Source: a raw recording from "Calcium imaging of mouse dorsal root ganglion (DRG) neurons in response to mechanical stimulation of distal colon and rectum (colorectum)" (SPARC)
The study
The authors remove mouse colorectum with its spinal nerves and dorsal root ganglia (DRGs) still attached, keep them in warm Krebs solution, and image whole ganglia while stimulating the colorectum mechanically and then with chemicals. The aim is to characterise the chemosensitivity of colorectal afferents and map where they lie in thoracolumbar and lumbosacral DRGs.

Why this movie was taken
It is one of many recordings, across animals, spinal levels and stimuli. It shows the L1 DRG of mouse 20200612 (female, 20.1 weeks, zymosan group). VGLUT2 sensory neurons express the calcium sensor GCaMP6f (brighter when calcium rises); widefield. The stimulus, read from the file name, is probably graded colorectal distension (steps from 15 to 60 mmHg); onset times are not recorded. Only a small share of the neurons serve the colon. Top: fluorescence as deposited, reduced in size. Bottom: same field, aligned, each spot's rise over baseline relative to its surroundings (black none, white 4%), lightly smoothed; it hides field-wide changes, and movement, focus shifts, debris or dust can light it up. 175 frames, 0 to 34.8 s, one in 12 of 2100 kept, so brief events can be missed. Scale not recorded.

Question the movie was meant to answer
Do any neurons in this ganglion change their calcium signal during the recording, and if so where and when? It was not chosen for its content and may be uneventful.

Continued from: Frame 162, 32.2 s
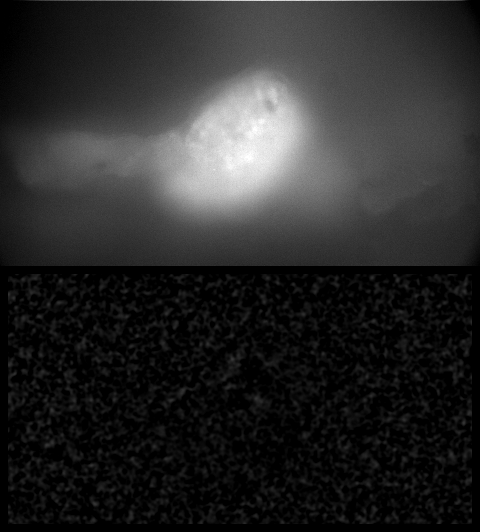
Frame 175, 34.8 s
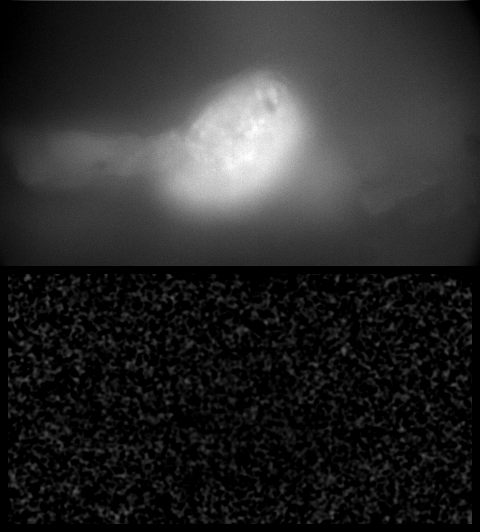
The ganglion ends the recording at rest, with no neuron firing clearly in these last seconds. No fifth slide comes, which fits a stimulus of four graded pressure steps that ended at about 30.3 s. The upper bundle-side gain is lost in the speckle by 32.6 s, and no strong inner gain follows near 32.4 s, as expected if those gains depended on the ganglion being pulled. A faint inner haze at 34.4 s is too weak and brief to count as firing.

The mid-ganglion spot is barely detectable through 33.6 s and gone by 34.0 s. Weak activity in one neuron could fade this way, but blurred light from neighbouring bright somata could too. The speckle strengthens across the whole field at 34.8 s, outside the ganglion as well, so it is noise and not recruitment of neurons.

Two cells probably flashed briefly earlier, at 18.0 and 24.6 s, both between pressure steps and not during a hold. This L1 ganglion therefore gave no clear sustained response to distension, but colonic afferents that fire only a spike or two, or lie out of focus, could have been missed.

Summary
In this L1 DRG, the somata of VGLUT2 sensory neurons sit in a dense oval beside their axon bundle. Stretch of the colorectum is known to open mechanosensitive channels in the endings of the few colonic afferents; spikes then reach the ganglion, where calcium entry at the soma brightens GCaMP6f. The ganglion began still and without local activity (0.0 s). It then slid as a whole four times, near 6.2, 12.7, 19.0 and 25.5 s, each time farther and for a little under 5 s, with returns near 10.9, 17.4, 23.8 and 30.3 s. That is probably the graded distension tugging the attached nerves. Two somata probably fired briefly: one beside the axon bundle at 18.0 s and perhaps 19.0 s, and one in mid-ganglion at 24.6 s. Neither kept firing through a pressure step. The larger upper gains flared at each slide, beside a matching loss, and are more probably local tissue movement. The ganglion ended at rest (34.8 s).

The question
The movie answers yes, weakly. A compact spot at the margin near the axon bundle rises about 1.5% at 18.0 s, decays within about 0.6 s and pulses again at 19.0 to 19.2 s. A mid-ganglion spot rises about 1.3% at 24.6 s and is gone by 25.0 s; at the same place a cell flashes repeatedly in a shear recording of this ganglion. I'm fairly confident both are neurons. The first pulse at the margin and the mid-ganglion pulse came between pressure steps, so neither is shown to be driven by distension. A broad, blurred gain in the lower ganglion from about 14.4 to 18 s could be a deep neuron, with low confidence. The strong upper patches (6.0, 12.6, 19.0, 25.6 s) and the mid-ganglion haze near 30.4 to 33.6 s are not convincing calcium, and the arcs are dust. Small, brief or deep responses could be missed.

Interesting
1. The ganglion's own movement seems to record the stimulus. Four slides of growing size, about 6.4 s apart, fit the 5 s steps of 15, 30, 45 and 60 mmHg used in a related preparation (PMC6513768); other distension recordings show the same staircase and the shear recordings I compared don't. Confidence is high for movement and good for its source. Log colonic pressure with the images to confirm it.

2. The two flashing somata came soon after the second and third steps ended. Release responses, sparse spontaneous firing or sensitisation by zymosan could each explain that; confidence in any one is low. Analyse all 2100 frames with motion correction, repeat timed distensions, compare untreated mice, and block spikes with tetrodotoxin, remembering that many visceral afferents also carry resistant sodium channels.

3. The upper ganglion alternates gain and loss between two neighbouring sites, and does so in time with tissue pulsing during shear. Loose tissue lying over that spot is my guess. A calcium-insensitive reference dye or confocal imaging there would separate movement from rapidly adapting neurons that fire as pressure rises.

